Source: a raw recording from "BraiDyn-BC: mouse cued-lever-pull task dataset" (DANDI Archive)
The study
25 water-restricted, head-fixed mice were trained over 15 sessions to pull a lever with the right forelimb within 1 s of a tone and hold it for water. The collection was made to relate cortex-wide activity to movement and to behavioural change during learning.

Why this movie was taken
It is one of many recordings, not chosen for its content: training day 6, male VGluT1-Cre::Ai162 mouse VG1-GC#105, awake. GCaMP6s in excitatory neurons reports population calcium, not single cells, through intact skull. Olfactory bulbs at top, visual cortex at bottom, left hemisphere on the left. Left panel: blue-excited fluorescence, fixed contrast. Right panel: blue minus violet dF/F (some vessel signal may remain), relative to each pixel's 25th percentile in the clip, black -6.1% to white +31.9%. 199 frames, 0-59.4 s, about 0.3 s apart, each averaging 9 raw frames, so faster changes are blurred. Spatial scale not recorded. Tones (0.2 s): 3.8 and 27.0 s (successful pulls; water 4.2, 27.4 s), 47.4 and 51.4 s (pulls too short, no water). Other pulls, mostly with licking, start near 0, 8.4, 13.4, 18.2, 22.5, 31.2, 33.9, 36.8, 39.6, 43.1 and 55.9 s.

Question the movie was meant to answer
Does activity across the dorsal cortex change around tones, pulls, licking and water, and if so where and when?

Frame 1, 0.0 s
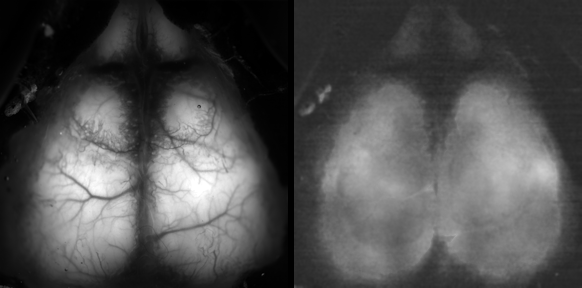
The dorsal cortex of this awake mouse is already active as the clip opens, in keeping with a pull that starts near 0 s outside any tone. The signal comes from excitatory, VGluT1-expressing neurons: when they fire, calcium enters and GCaMP6s brightens, so each pixel sums many cell bodies, dendrites and axons, and lags their spiking by tenths of a second. Frontal motor areas lie behind the olfactory bulbs, somatosensory cortex lies laterally, retrosplenial cortex flanks the midline and visual cortex lies at the back. Thalamic, corticocortical and callosal connections link these areas, so one movement can engage both hemispheres. The experiment asks how they respond to tone, pull, licking and water in a mouse still learning the task.

Both hemispheres sit above their low-activity reference, most strongly in lateral, probably somatosensory, cortex, with the strongest focus at the right lateral edge. Anterior frontal cortex is moderately raised, while medial frontal cortex and parts of posterior cortex are lower. This pattern could reflect limb and orofacial feedback from pulling and licking, or general arousal; without a preceding frame, its onset is unknown. Thin streaks along large veins near the midline are probably residual blood signal rather than neuronal activity.

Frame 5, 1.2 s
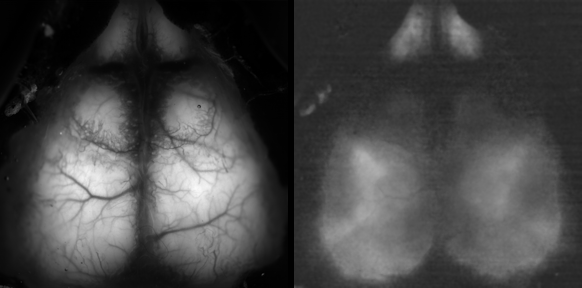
Somatosensory cortex surges and then quiets, probably as the forelimb and body send feedback from the opening pull and a second brief lever movement at 0.6 s. The rise is bilateral but strongest in the left hemisphere, peaking near 0.6 s in what is probably limb cortex (about 32% on the left, 26% on the right). The left-sided bias fits crossed sensory pathways from the working right forelimb, though posture or licking could contribute. The right lateral focus peaks slightly earlier, near 0.3 s, so it probably reflects a partly separate, perhaps orofacial, input. Frontal cortex declines by 0.9 s while the somatosensory signal persists, suggesting motor drive subsides before sensory-related calcium clears.

By 1.2 s most of the cortex has dimmed sharply, leaving somatosensory cortex and a posterolateral band modestly raised. Debris outside the brain dims in step, as expected if it only scatters cortical light, so it gives no reason to doubt the fall. Both olfactory bulbs brighten by 0.6 s, peak near 0.9 s and remain high as cortex falls. Their separate timing argues against one uniform arousal signal; mitral and tufted cells may be responding to sniffing or odour, but breathing was not measured here.

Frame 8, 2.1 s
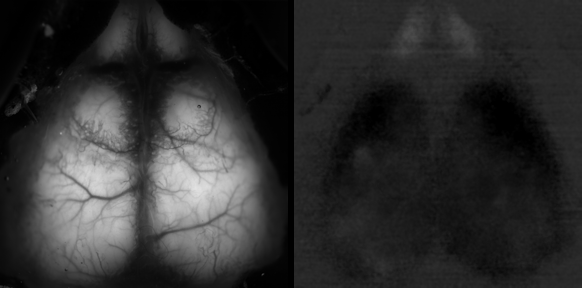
The dorsal cortex is falling into a quiet state after the opening pull, and excitatory activity is subsiding in a front-to-back order. Anterolateral frontal cortex, probably including licking and forelimb motor areas, drops below its low-activity reference in both hemispheres by 1.5 s and deepens to about -6% by 2.1 s, while lateral and posterior cortex follow. The last clear cortical remnant is the small left focus in probable forelimb somatosensory cortex, which supports lingering, crossed limb input or slower calcium clearance after a stronger response.

Loss of motor and sensory drive would let pumps and buffers clear calcium, and GCaMP6s adds its own slow decay. Because the reference is each area's lower quartile, the frontal undershoot marks one of its quietest moments rather than proven suppression below rest; local inhibition or incompletely corrected blood volume could contribute. The olfactory bulbs decline from their 0.9 s peak but still glow faintly at 2.1 s, after frontal cortex has emptied, so their response outlasts frontal activity yet is transient, probably following a brief sniffing bout.

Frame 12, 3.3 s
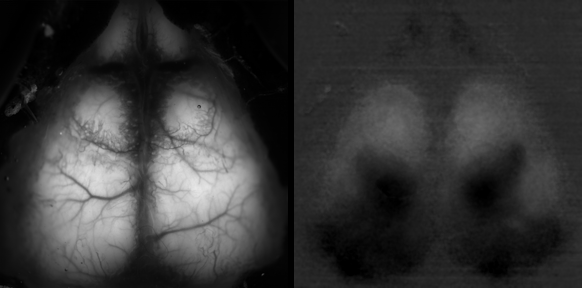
Excitatory neurons in frontal cortex become active again while probable limb and trunk somatosensory cortex goes quiet, so one quiet state gives way to a regional split. Frontal cortex leaves its undershoot by 2.4 s, rises in both hemispheres from 2.7 s and stays raised through 3.3 s. That rapid rebound weakens slow blood-volume change as the main cause of the earlier frontal dip. No tone, pull or lick contact is recorded in these seconds and the body is almost still on the load sensor, so the rise is not evoked by the task or by gross movement; spontaneous activity, anticipation or small facial movements could explain it.

The left limb remnant is gone by 2.4 s, and paired medial somatosensory zones and posterior, probably visual, cortex drop below reference. The still body fits the somatosensory low, with local inhibition possible and residual blood signal perhaps deepening it. Lateral cortex, probably whisker- or mouth-related, flares near 3.0 s, more on the right, then fades, perhaps a brief whisking bout. The olfactory bulbs stay near or slightly below reference, so their activity is not tied to the frontal rise.

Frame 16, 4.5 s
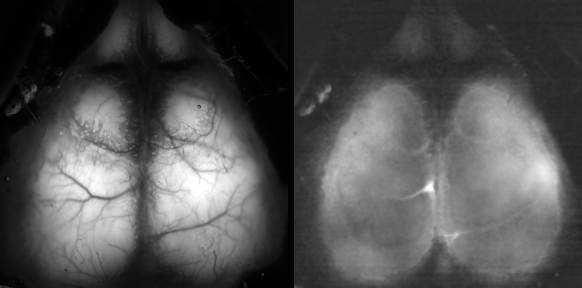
The tone and the successful pull recruit excitatory neurons across nearly the whole dorsal cortex, ending the regional split. Just before the tone, frontal cortex fades slightly and the somatosensory and posterior lows deepen, which argues against a steady anticipatory ramp. By 3.9 s frontal, lateral and midline retrosplenial cortex rise first while limb and trunk cortex stays low. By 4.2 s both hemispheres are high, most strongly in anterolateral frontal and right lateral cortex. Tone, pull, licking and water all start within 0.4 s, so their contributions cannot be separated; motor drive, limb feedback and arousal probably combine. In other tasks too, movement recruits widespread bilateral cortical activity (PMC8324299).

By 4.5 s medial frontal cortex dims, while anterolateral frontal cortex holds and right lateral cortex, probably whisker or orofacial, stays strongest, perhaps through licking or whisking. The olfactory bulbs have barely begun to rise, again later than the cortex, consistent with renewed sniffing. Sharp signals along midline veins appear without a measurable sideways shift of the brain, so they are probably residual blood signal, and part of the global rise may not be neuronal.

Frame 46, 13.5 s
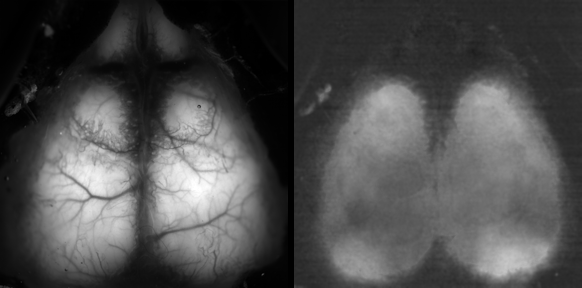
The cortex first sustains its rewarded response and then repeats the cycle without tone or water, so the pull with its licking and arousal is enough to drive it. While the mouse holds the lever and licks until 5.6 s, anterolateral frontal cortex sinks to about half its 4.2 s peak, but limb and trunk cortex builds until about 6.0 s, near release. Limb activity stays high to 7.2 s as the bulbs peak near 6.9 s.

After the uncued pull (8.4-9.7 s), activity is widespread within 0.6 s; limb and trunk somatosensory cortex peaks in both hemispheres near 9.9 s, just after release, while medial frontal cortex stays lower. The comparable rise on both sides weakens my earlier emphasis on crossed right-forelimb input and suggests bilateral limb or postural feedback. The bulbs again lag, peaking at 10.2 s and outlasting frontal activity at 10.8 s.

Anterolateral cortex then falls below reference by 11.4 s. Frontal neurons recover by 12.3 s and at 12.6 s are as active as during a pull, though none is recorded and medial limb cortex stays low until the next pull at 13.4 s. Posterior, probably visual, cortex is also strongly active by 12.9 s, unlike its low before the tone, so it probably follows a separate input or internal state, perhaps eye movement.

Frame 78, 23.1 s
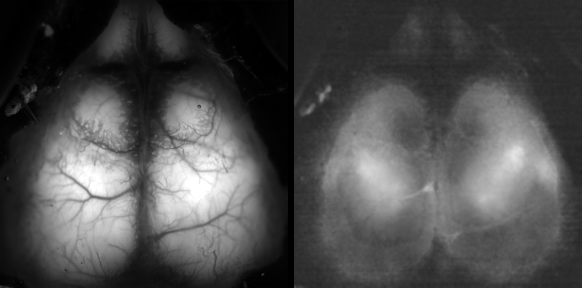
The pulls at 13.4 and 18.2 s again drive the cycle of broad activation, somatosensory peak, late olfactory bulb response and front-first quieting, and by 23.1 s the next pull has restarted it. In both, the right forelimb zone is clearly the stronger for a time: it outlasts the left at 15.0 s (about 22 against 13%) and leads at 19.2 s, before the sides match by 19.8 s. Since the right hemisphere mainly receives left-body input, bracing or stepping by other limbs probably contributes. At 23.1 s, the sides are nearly balanced, so this bias varies between pulls.

Small paired foci in posteromedial somatosensory cortex, probably hindlimb or trunk, outlast surrounding activity from 21.0 to 21.9 s, while frontal neurons recover first. Sustained postural input or slow calcium clearance could explain this; the quiet state is therefore not always a complete somatosensory silence. Visual cortex, active before the 13.4 s pull, is low at 22.5 s, supporting a separate drive. Bright veins at 23.1 s suggest residual blood signal atop the neuronal rise.

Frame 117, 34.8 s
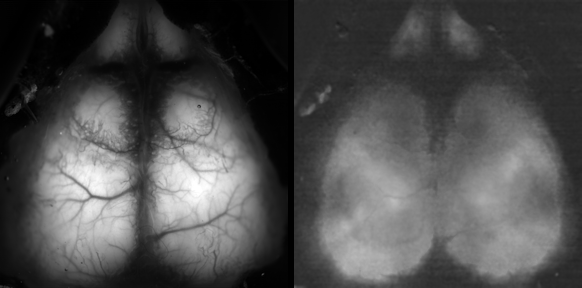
The second rewarded trial gives a long response, and the pull cycle is then compressed. Frontal and lateral cortex are already active from 25.5 to 26.4 s, before the 27.0 s tone and with no pull or lick recorded, while limb and visual cortex stay low. With tone, pull and water between 27.0 and 27.4 s, frontal cortex leads and both hemispheres follow. Medial frontal cortex fades by 28 s, but limb and trunk cortex climbs to about 25-29% near 29 s as pulling and licking continue to 29.4 s. This fits motor drive at onset and feedback throughout the movement.

The bulbs build through this bout and peak at 30.3 s, about a second after the last lick, when frontal cortex is low. This again looks like a late aftereffect of the bout, probably sniffing; whisker cortex shows no separate flare.

Pulls at 31.2 and 33.9 s restart the cortex before it rests long. Frontal cortex is deepest at 33.3 s and partly recovers by 33.6 s while limb cortex stays at its low, so front-first quieting survives the faster pace. Visual cortex joins after each pull, stays slightly raised through the lull, and is among the most active regions at 34.8 s, suggesting a varying visual, eye-movement or arousal input. Veins are brightest at 28.8 s and faint at 34.8 s, so they do not simply track the neuronal signal.

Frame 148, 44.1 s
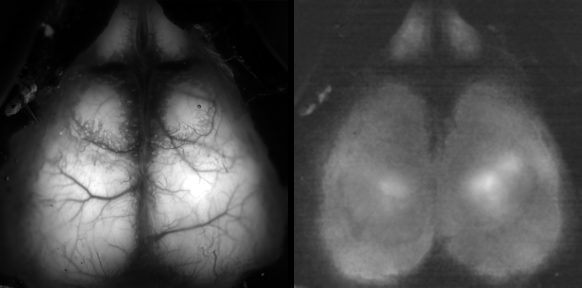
The pull cycle persists, and the pulls at 36.8, 39.6 and 43.1 s show its order clearly. At 36.6 and 39.6 s frontal and lateral, probably orofacial or whisker, cortex leads in both hemispheres while limb somatosensory cortex and the bulbs stay low, so lateral cortex can be active without the bulbs. Limb cortex peaks at 37.5 and 40.5 s, just after each pull ends, and the bulbs at about 38 and 40.8 s, fitting movement feedback and later sniffing. Visual cortex joins strongly at 37.2 s but weakly at 40.2 s, so its share still varies.

After the frontal low near 41.7 s, recovery starts by 42.0 s in paired anterolateral patches and spreads medially by 42.9 s as limb cortex goes quiet. Tongue-jaw motor cortex lies anterolaterally in mice (PMC6859494), but no spout contact is recorded here, so this could be preparation or small jaw movements. The left limb focus outlasts the right at 42.0 s, yet the right dominates at 44.1 s, so the dominant side still varies.

Veins brighten at 40.2 and 43.5 s but not 0.6 s later, so their absence at 34.8 s may reflect cycle phase. The brain image does not shift measurably, so they probably mark a brief blood change during the pull.

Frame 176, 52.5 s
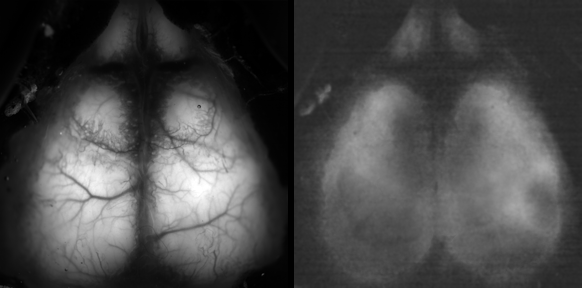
Frontal neurons switch on well before the 47.4 s tone, and the short, unrewarded pull at 47.6 s then drives a full cycle, so reward is not needed even on a cued attempt. Frontal cortex climbs from 45.6 s, reaches about 10% by 46.5 s and 18% at 47.1 s, with no pull or lick recorded. It must therefore reflect preparation, an internal state or a small unrecorded movement rather than the tone. Activity is broad at 48.0 s; limb somatosensory cortex peaks at 48.6-49.2 s, strongest on the left. The lever was released by 47.7 s, so crossed feedback from that pull alone fits poorly; licking to 48.7 s and continued limb or body movement are likelier. Frontal cortex falls first, the bulbs outlast it, and most of the cortex is near or below reference by 50.4 s.

The second tone (51.4 s) helps separate sound from movement. A one-sided focus in right, probably whisker, cortex and mild frontal activity are present from 51.0 s, before it, and neither changes clearly in the next half second. Anterolateral activation then jumps from about 8 to 20% at 52.2 s, as the lever moves and licking starts, so the rise accompanies the pull rather than following the tone directly. The right focus probably reflects left whisker contact or movement.

Veins brighten at 48.0 s, fade, then return at 49.2 s; repeated licking or body movement could cause this.

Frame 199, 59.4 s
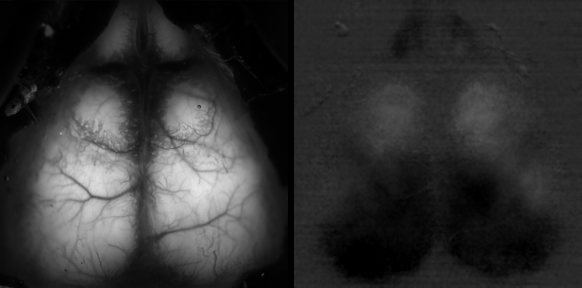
The cortex completes one more uncued, unrewarded pull cycle (55.9 s) and ends in the frontal-active, posterior-quiet state seen before earlier pulls. Anterolateral frontal neurons are strongly active in both hemispheres by 54.9 s, a second before this pull, so feedback from it cannot be the cause. No lick contact is recorded until 56.0 s and the body is nearly still, which leaves preparation, an internal state or small facial movements. In other mice, cortex-wide activity changes seconds before self-initiated lever pulls while body movement declines (PMC9671502). Limb somatosensory and visual cortex are deeply low at 55.5 s but raised by 56.1 s, probably too fast for blood volume alone.

Limb cortex lights up on both sides at 56.7 s, then the right surges ahead at 57.0 s as the bulbs rise. The dominant side can therefore change within one pull, perhaps as the left limbs brace. The right focus lingers through 58.2 s, after frontal cortex has fallen below reference.

By 59.4 s medial frontal neurons are modestly active again while limb and visual cortex fall quiet. The clip ends here, so whether this prepares another pull remains unknown.

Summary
Excitatory neurons across this mouse's dorsal cortex work in repeated cycles tied to the lever pulls, probably as motor commands, limb and mouth feedback and arousal combine. In right somatosensory cortex, the kymograph shows a bright band with every listed pull, from 0 to 55.9 s, with a low between most of them. In a typical cycle, frontal and lateral cortex rise first (39.6 s), most of both hemispheres join, and probable limb somatosensory cortex follows and peaks on average 0.1–0.3 s after pulling and licking end (9.9, 40.5, 44.1 s). Its response lasts longer when the bout is longer (r = 0.90 over 14 pulls), as sustained feedback would. Frontal cortex quiets first, and the olfactory bulbs outlast it (10.8, 30.3 s). Frontal neurons often recover while limb and posterior cortex is quiet (3.3, 59.4 s). The cycle compresses when pulls come close together (31.2, 33.9 s). The stronger limb side varies. Visual cortex rises after each pull by differing amounts and can be high (12.9 s) or low (22.5 s) beforehand. Residual blood signal probably adds to some changes, especially on veins.

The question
Partly answered. Activity clearly changes around pulls, in both hemispheres: frontal and lateral cortex lead, limb somatosensory cortex follows, and lows come after (39.6, 40.5 and 41.7 s). Neither tone nor water is needed, because uncued pulls (8.4, 13.4, 55.9 s) and the unrewarded pull at 47.6 s drive the same cycle. No separate tone response was seen. At 3.8 and 27.0 s tone and pull nearly coincide; before the 27.0 and 47.4 s tones frontal cortex was already active; and after the 51.4 s tone activity changed little until the pull at 52.2 s. In another session of this mouse (day 10), nine tones without a pull drew no consistent response, though a brief or auditory one could be missed. Licking cannot be separated from pulling, nor water from either. One clip with two rewards cannot show changes with learning.

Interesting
First, frontal neurons are active while much of limb and posterior cortex is quiet before several pulls (3.3, 25.5–26.4, 42.9, 46.5, 54.9 s) and again at 59.4 s; at 12.6 s visual cortex is active too. No lick contact is recorded then and the body is often nearly still, so spout licking or gross movement is unlikely. The state is absent before other pulls (8.4, 33.9 s). It could be preparation, a resting state or small facial movements; activity preceding self-initiated lever pulls is known in other mice (PMC9671502). I am confident of the pattern but unsure of its meaning. Paw and face video, then brief frontal silencing, would test it.

Second, the two rewarded pulls give the longest bands in the kymograph (about 4.2–7.2 and 27.3–30.0 s, roughly 3 s against at most 2.1 s for other pulls). They also have the longest pull-and-lick bouts, so prolonged feedback may suffice, with reward or arousal perhaps adding. Confidence is low with two cases. Comparing many trials matched for bout length, with water sometimes omitted, would separate these.

Third, the olfactory bulbs peak 0.5–1.3 s after licking ends in each later bout, well after the cortex, and lag similarly in a later session of this mouse. A sniffing bout following the movement would fit, since bulb neurons lock to sniffing even without odour (PMC7378796). The timing is sure and the cause is a guess; recording breathing would test it.

